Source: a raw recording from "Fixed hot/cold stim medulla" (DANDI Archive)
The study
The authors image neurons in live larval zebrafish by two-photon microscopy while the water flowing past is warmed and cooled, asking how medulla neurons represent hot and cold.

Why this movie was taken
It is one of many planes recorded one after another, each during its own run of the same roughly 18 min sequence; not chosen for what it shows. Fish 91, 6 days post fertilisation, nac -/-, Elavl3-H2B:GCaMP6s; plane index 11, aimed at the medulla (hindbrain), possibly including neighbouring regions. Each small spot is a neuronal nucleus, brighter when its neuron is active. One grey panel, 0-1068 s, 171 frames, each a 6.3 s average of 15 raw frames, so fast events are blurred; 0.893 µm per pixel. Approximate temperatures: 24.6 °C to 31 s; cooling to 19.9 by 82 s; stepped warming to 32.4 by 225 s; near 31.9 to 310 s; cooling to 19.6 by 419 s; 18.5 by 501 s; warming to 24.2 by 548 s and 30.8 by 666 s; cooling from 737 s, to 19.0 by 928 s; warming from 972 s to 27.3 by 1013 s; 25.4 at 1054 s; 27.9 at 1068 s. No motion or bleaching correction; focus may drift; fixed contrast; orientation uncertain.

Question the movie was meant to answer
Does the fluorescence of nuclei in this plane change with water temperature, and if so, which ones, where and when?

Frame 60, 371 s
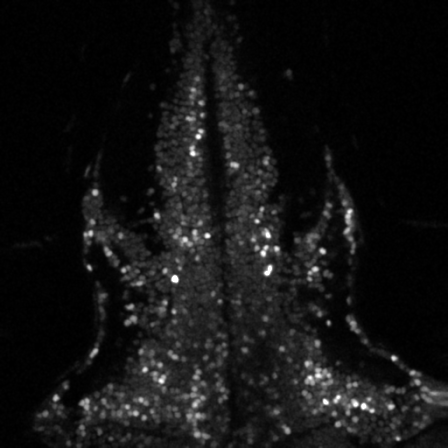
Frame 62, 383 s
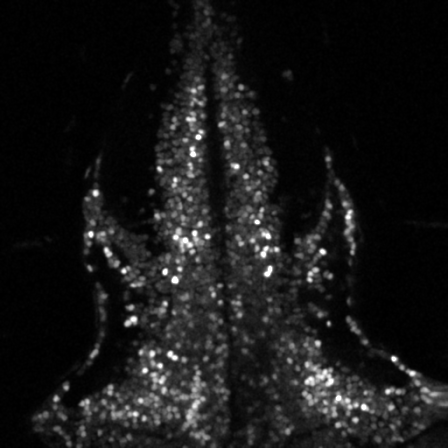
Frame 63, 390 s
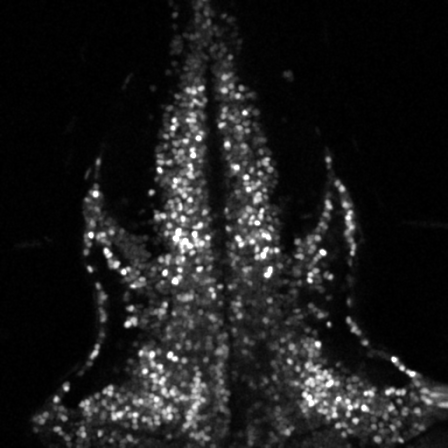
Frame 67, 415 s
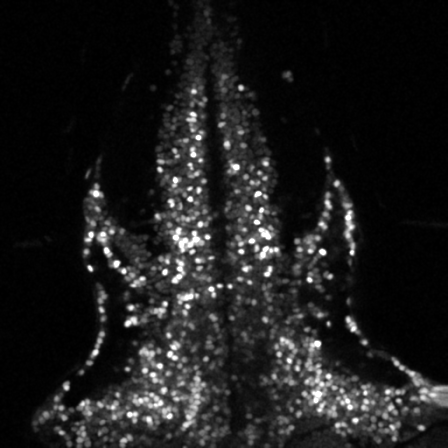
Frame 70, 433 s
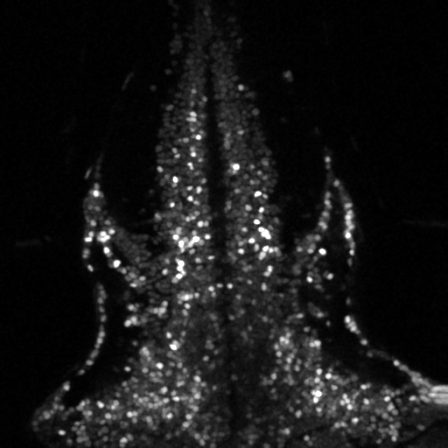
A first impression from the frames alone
A roughly bilateral set of nuclei is among the earliest and brightest as the fish cools out of heat, at similar temperatures in two coolings. Seen: at 364-371 s one nucleus in one half and a touching pair in the other stand out while most of the medulla is dim. What look like the same cells are dim at 792 s, bright on one side at 798 s with almost unchanged outlines, bright on both sides at 823 s, and faded by 854 s. The background places both episodes at roughly 27-25 °C on falling temperature. Inference: an identifiable bilateral cell type may signal relief from heat or passage down through a preferred range, rather than cold itself. They fade in the third cooling before deep cold arrives. Cooling rate is an alternative, because the late fading coincides with the cooling stall, and depth drift by 854 s contributes.

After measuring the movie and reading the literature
Three hindbrain nuclei brighten while water cools
In one zebrafish larva, one hindbrain nucleus on the left and two at a roughly matching level on the right brighten strongly in all three coolings that follow warm water and dim again once the water stays cold, which fits falling temperature better than relief from heat, although focus drift leaves the cause unproven.

The decisive tests, cooling at different rates and from different starts at fixed focus, cannot be run on these films. What follows is therefore a well-seen response with an unproven cause.

When water around this larva cools from about 32 °C, one nucleus on the left of the medulla and a touching pair on the right become conspicuous. Of 738 nuclei they rank 1, 2 and 5 for rise in the first such cooling and 1, 2 and 3 in the second. They pass twice baseline at 27.9 °C, and at 28.6-26.9 °C. They are early, not first: 26 and 14 nuclei precede them.

The first reader proposed relief from heat, or a preferred range, rather than cold itself. The last part holds: 3 of 3 sit near baseline in both cold holds. The rest is weaker. All three brighten in 3 of 3 coolings after heat, including 24 to 19 °C over two minutes after heat ended. On the best-focused frames smoothed cooling rate tracks them best (0.75-0.81), against a 24.5-28 °C band (0.25-0.40), cold level (0.26-0.33) and recent heat (about zero). These are correlations within one run.

Several measurements go the other way. In the first cooling, before heat, only the left nucleus responds clearly, and at a different focus; the right pair reads 52 and 60 against 116 and 101 at a depth-matched moment of the last cooling. In the short cooling near 1040 s the trio stays dim, but focus is too poor to judge. The left nucleus is bright at 866-873 s, when temperature barely moves. Heat history thus remains possible for the pair.

Focus drifts with temperature. In the second episode brightness follows focus with r = 0.87-0.91, so the fade cannot be timed. Drift does not make the response: at matched structure the nuclei read 31-35 at 32 °C and 212-242 during cooling.

A neighbouring plane in its own run shows the same positions brightening in the cooling from 32 °C. Across five other movies 136 nuclei rise early in both coolings, 42 of them transient in cold, but only three movies exceed both control windows. Whether this trio exists in another fish is untested.

No paper on the dataset was found. Transient, relative coding of cooling is known in mouse cortex (PMC9946826); a zebrafish hindbrain example is a new case of a known kind.

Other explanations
(1) Relief from heat, or heat history. FOR: R1/R2 at most 61-68 in the first cooling, 213-231 in the last. AGAINST: the recent-heat term correlates near zero and weighting rate by heat does worse than rate alone; L brightens at 37 s without heat, though at a different focus, where it could be another nucleus. Likelihood 0.15.
(2) Preferred 25-28 °C band. FOR: onset near 28 °C twice. AGAINST: still bright at 20-21 °C (402-414 s), bright again at 22-19 °C; correlation 0.25-0.40. Likelihood 0.05.
(3) Sustained cold. AGAINST: near baseline at 18.5-19 °C; correlation 0.26-0.33. Likelihood 0.03.
(4) Focus drift alone. FOR: r = 0.87-0.91 in the second episode. AGAINST: at matched structure (0.83) 251 s at 32 °C reads 32/31/35 and 822 s reads 242/212/222; focus explains less over the whole run (0.35-0.43). It distorts timing and size. Likelihood 0.07.
(5) Motor or arousal signal during cooling: untested, likelihood 0.10.

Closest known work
Nearest, PMC9946826 (opened, passages): mouse cortical imaging. Same: transient cool responses, and cooling coded as relative change rather than absolute temperature. Differs: mouse cortex, forepaw stimuli of seconds. Left as new: only an example in larval zebrafish hindbrain, with a few nuclei on both sides, under slow ramps.
PMC13171105 (opened, passages): mouse cold-selective spinal projection neurons. Same: neurons answering skin cooling. Differs: mouse spinal cord, no slow cooling out of heat in the passages read.
PMC13742151 (abstract only): mouse parabrachial cold-responsive neurons. Same: hindbrain and cold. Differs: pain relief, mouse.
PMC10624821 (abstract only): Drosophila ON transients independent of absolute temperature. Differs: independent of direction.

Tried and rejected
Withdrawn from my first version: that 54 nuclei in fish 88 share the same transient profile. The test gives 22 of 54. Also withdrawn: that the class is common in all five other movies. Control windows give comparable or larger counts in two: plane 3, 24 against 72 (warming); plane 1, 12 against 26 (held hot). Fish 88 (54 against 1 and 1), fish 85 (15 against 0 and 4) and plane 10 (31 against 9 and 14) exceed both; the main movie gives 49 against 14 and 20. Dimming at the stall was not general: median remaining 0.84 in plane 3 and 1.27 in plane 1.
Brightness change of the whole field: rejected, neighbours flat.
Processing: a single plane, so no projection. The 6.3 s averaging cannot create responses lasting 60-100 s but blurs onset by a frame; fixed contrast clips the peaks; smoothing can mix L with its neighbour; uncorrected focus drift is the real risk. The excerpt covers nearly the whole run (raw frames 1-2565 of 2576).

